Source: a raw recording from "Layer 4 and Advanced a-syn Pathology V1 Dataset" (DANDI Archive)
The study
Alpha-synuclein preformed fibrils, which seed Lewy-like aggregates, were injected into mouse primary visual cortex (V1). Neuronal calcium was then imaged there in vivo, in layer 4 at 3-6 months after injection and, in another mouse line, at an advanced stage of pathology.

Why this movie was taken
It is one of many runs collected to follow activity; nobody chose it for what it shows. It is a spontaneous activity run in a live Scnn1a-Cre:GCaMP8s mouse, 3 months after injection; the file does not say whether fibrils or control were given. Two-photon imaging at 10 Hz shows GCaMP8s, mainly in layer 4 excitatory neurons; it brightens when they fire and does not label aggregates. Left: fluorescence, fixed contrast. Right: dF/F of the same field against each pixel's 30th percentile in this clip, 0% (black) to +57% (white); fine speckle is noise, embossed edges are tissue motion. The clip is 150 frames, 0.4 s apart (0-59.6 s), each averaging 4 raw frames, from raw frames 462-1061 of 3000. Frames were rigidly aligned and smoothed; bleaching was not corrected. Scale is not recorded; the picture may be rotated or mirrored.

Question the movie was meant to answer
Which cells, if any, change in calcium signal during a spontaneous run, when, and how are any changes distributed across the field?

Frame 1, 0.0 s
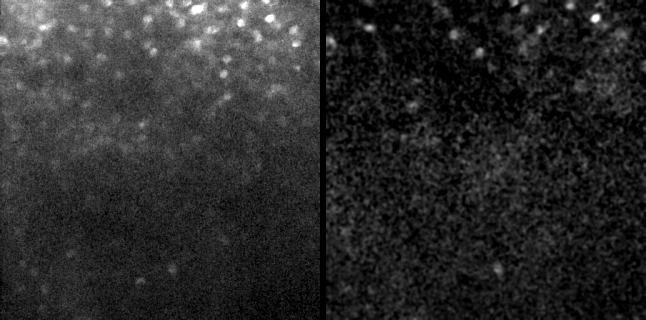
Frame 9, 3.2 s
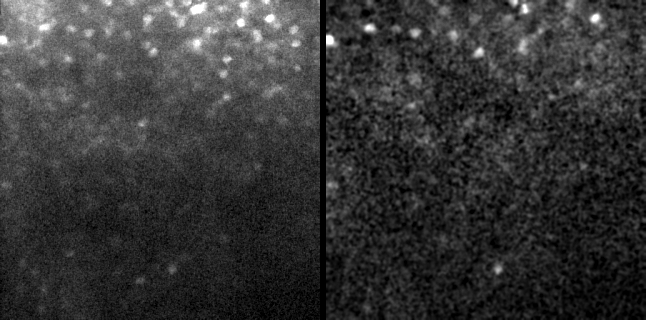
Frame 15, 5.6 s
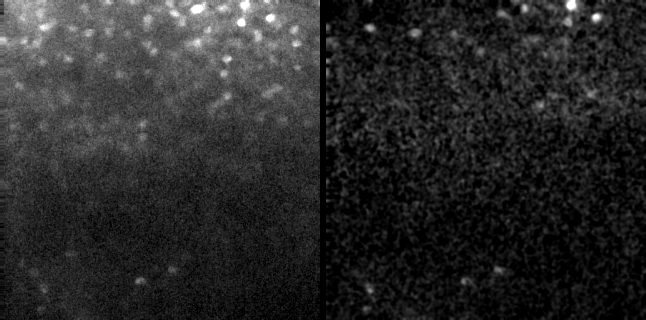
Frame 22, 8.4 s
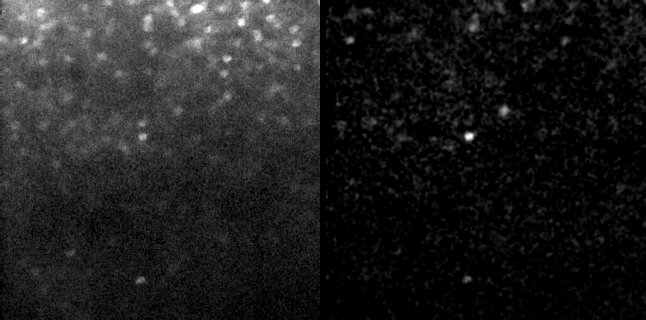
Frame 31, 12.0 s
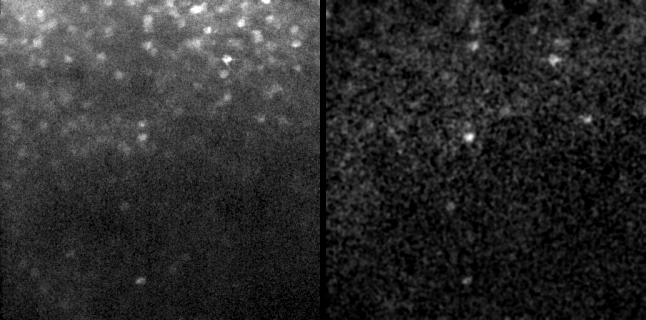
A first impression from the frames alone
Two separate neighbour pairs alternate, and their exchanges fall near the same turnovers. Seen: the lone distant cell is high at 0-5.6 s and again at 36.8-41 s, while its neighbour is high mostly at 12-28 s. In the close pair one member dominates from 7.2 s to about 29-31 s, and its partner takes over at 30 s and flares at 42.8, 46 and 47.6 s. Both swaps lie near the 6 and 29 s turnovers. Inference: selective input or local inhibition could make neighbours exclusive. Two neighbours lying at different depths would also exchange with a plane shift, so these pairs are the most telling place to test that artefact. The pair's joint flare at 6.8 s shows exclusivity is not absolute.

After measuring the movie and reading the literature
Neighbouring cell pairs take turns only loosely
Two pairs of nearby neurons in one minute of recording from a mouse's visual cortex brighten at mostly different times, but such opposition is about as common between distant cells, so nothing shows that neighbours silence each other.

No z-stack, behaviour record or full-length run was available, so cause and mechanism are untested. What could be tested is whether two neighbouring pairs of cells trade places, and whether neighbours do so unusually.

The brightness changes are there in all four cells. In the close pair, the lower cell (B) flares at 7.6 s and stays high until about 29 s, while the upper cell (A) jumps at 30 s and flares near 43, 46 and 47.6 s. The lone distant cell (C) is bright at 0-5.6 s and 37-41 s, its neighbour (D) mainly at 12-28 s.

The shared timetable is only partly right. Two of four cells step near 6 s and two of four swap near 29-30 s; D climbs gradually and C returns near 38 s.

Exclusivity is weak. A-B and C-D correlate at -0.17 and -0.26 and turn slightly positive in the second half. They sit at the 26th and 17th percentile of all pairs in the field. A and B are high together in 10 frames against 20.7 expected, but 248 of 2086 distant pairs pass the same test, against 3 of 16 closest pairs. Across five movies, none shows a clear excess of opposition among near neighbours. Two results go the other way: A-B overlap is low at every threshold, and C is more opposed to D than to all but 3 of 69 distant cells.

The simplest reading, an inference, is membership in slow field-wide changes: B and D, 143 px apart, rise together (r=0.79), while A-D and B-C are more opposed than the neighbours. Because B and D share a time course, those cross pairs are not independent evidence. Chance among a few slow traces in 60 s remains a real rival.

Tissue or plane movement may contribute at 6 s. There 39% of cells step, texture away from active cells breaks most, and an image-edge ratio changes for good. Neuropil activity could alter the texture too. At 29 s texture change is ordinary. The large events look transient-like with largely preserved footprints, although B's centroid moves 0.8 px. Averaging cannot produce swaps lasting seconds; the short excerpt can make slow traces look exclusive, and rigid alignment leaves plane shifts in place.

The record gives no injection identity, and no source paper was found. The nearest paper opened reports diverse state responses of V1 excitatory cells, layer 4 included; axial-motion artefacts are also known. The observation is partly right, neighbour exclusion is not supported, and no link to alpha-synuclein can be drawn. Interest is low.

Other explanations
1. Plane shift or tissue movement contributes at 6 s (about 50%, not exclusive with the best explanation; about 15% as the main cause). For: inactive-pixel texture breaks most in the clip at 6-6.4 s in 3 of 3 bands (1500 vs median 521; 517 vs 184; 171 vs 76); left-edge ratio steps 0.95 to 0.91 at about 6.4 s without returning; steps of both signs (21 of 43 up). Early and late ROI patterns resemble each other relative to the middle (r=0.35-0.72), as a returning plane would give; an ending ensemble would too. B's centroid moves 0.8 px. Against: no exceptional texture break at 29 s (486 vs 521; 245 vs 184; 127.5 vs 76); texture between epochs correlates 0.95-1.00; change times spread 5.1-11.8 s; local shifts up to about 0.2 px. Neuropil activity could also change texture. The decisive test, depth in a z-stack, cannot be run.
2. Local inhibition or selective input (about 7%). For: low A-B overlap; C's unusual opposition to D. Against: ordinary r among all pairs; positive r after 30 s; joint flare; 0 of 5 movies with a clear neighbour excess.
3. Chance among slow traces (about 20% as sole cause; few effective samples). For: pairs were chosen by eye; 12% of far pairs pass p<0.05. Against: B-D coupling and synchronous steps at 6 s exceed shift nulls.
4. Crosstalk or bleaching (<3%): separate footprints; field mean varies by about +/-8% without a matching step.

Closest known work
Nearest opened: PMC5030095 (passages): mouse V1 layers 2/3 and 4, diverse locomotion responses of excitatory cells. Same area and layer, a candidate source of mixed-sign state changes; no neighbour pairs in the passages read. Left as new: only two loosely opposed pairs in one clip, which is not a new kind of result.
PMC8643497 (passages): alpha-synuclein fibril mice, two-photon imaging, pairwise correlations against circular shuffles; synchrony raised during whisking, not when stationary. Differs: S1 layer 2/3, nine months, no neighbour alternation in the passages read.
PMC10774145 (passages): V1 ensemble photoactivation suppresses cells beyond 30 um and activates closer similarly tuned cells, though compact cotuned ensembles give net suppression at all distances. Driven, not spontaneous; scale here is unknown, so distances cannot be compared.
PMC5911487 (passages): firing a single pyramidal cell reliably drives <1% of neighbouring layer 2/3 cells, with a few suppressed; readout was layer 2/3, so it bears only indirectly on layer 4.
PMC7318612 (passages): axial shifts of several microns in awake imaging mimic activity; gives the method for rival 1.
PMC8376248 (not opened, abstract): V1 spontaneous ensembles, which B-D-H resemble.

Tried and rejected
First phase-correlation script failed on a keyword, rerun. Raw registration shifts could not be read from image borders; only a weak left-edge ratio was usable. Texture-axis regression is partly circular. The step-reversal test (6 s vs 29 s r=-0.43 across 74 ROIs) fits a returning plane or an ending ensemble and shares the middle epoch. Same-cell repetition rejected because fields scarcely overlap. My earlier wording that each cell is just as opposed to a far cell was too wide: it fails for C (3 of 69) and was withdrawn. Circular-shift p values in slow traces proved lenient (12% of far pairs at p<0.05). Processing: averaging 4 raw frames and smoothing cannot make a swap lasting seconds, but the 60 s excerpt of a 300 s run makes two slow traces look exclusive easily, and rigid alignment cannot correct a plane shift. The dF/F panel's clip-based baseline was not used.

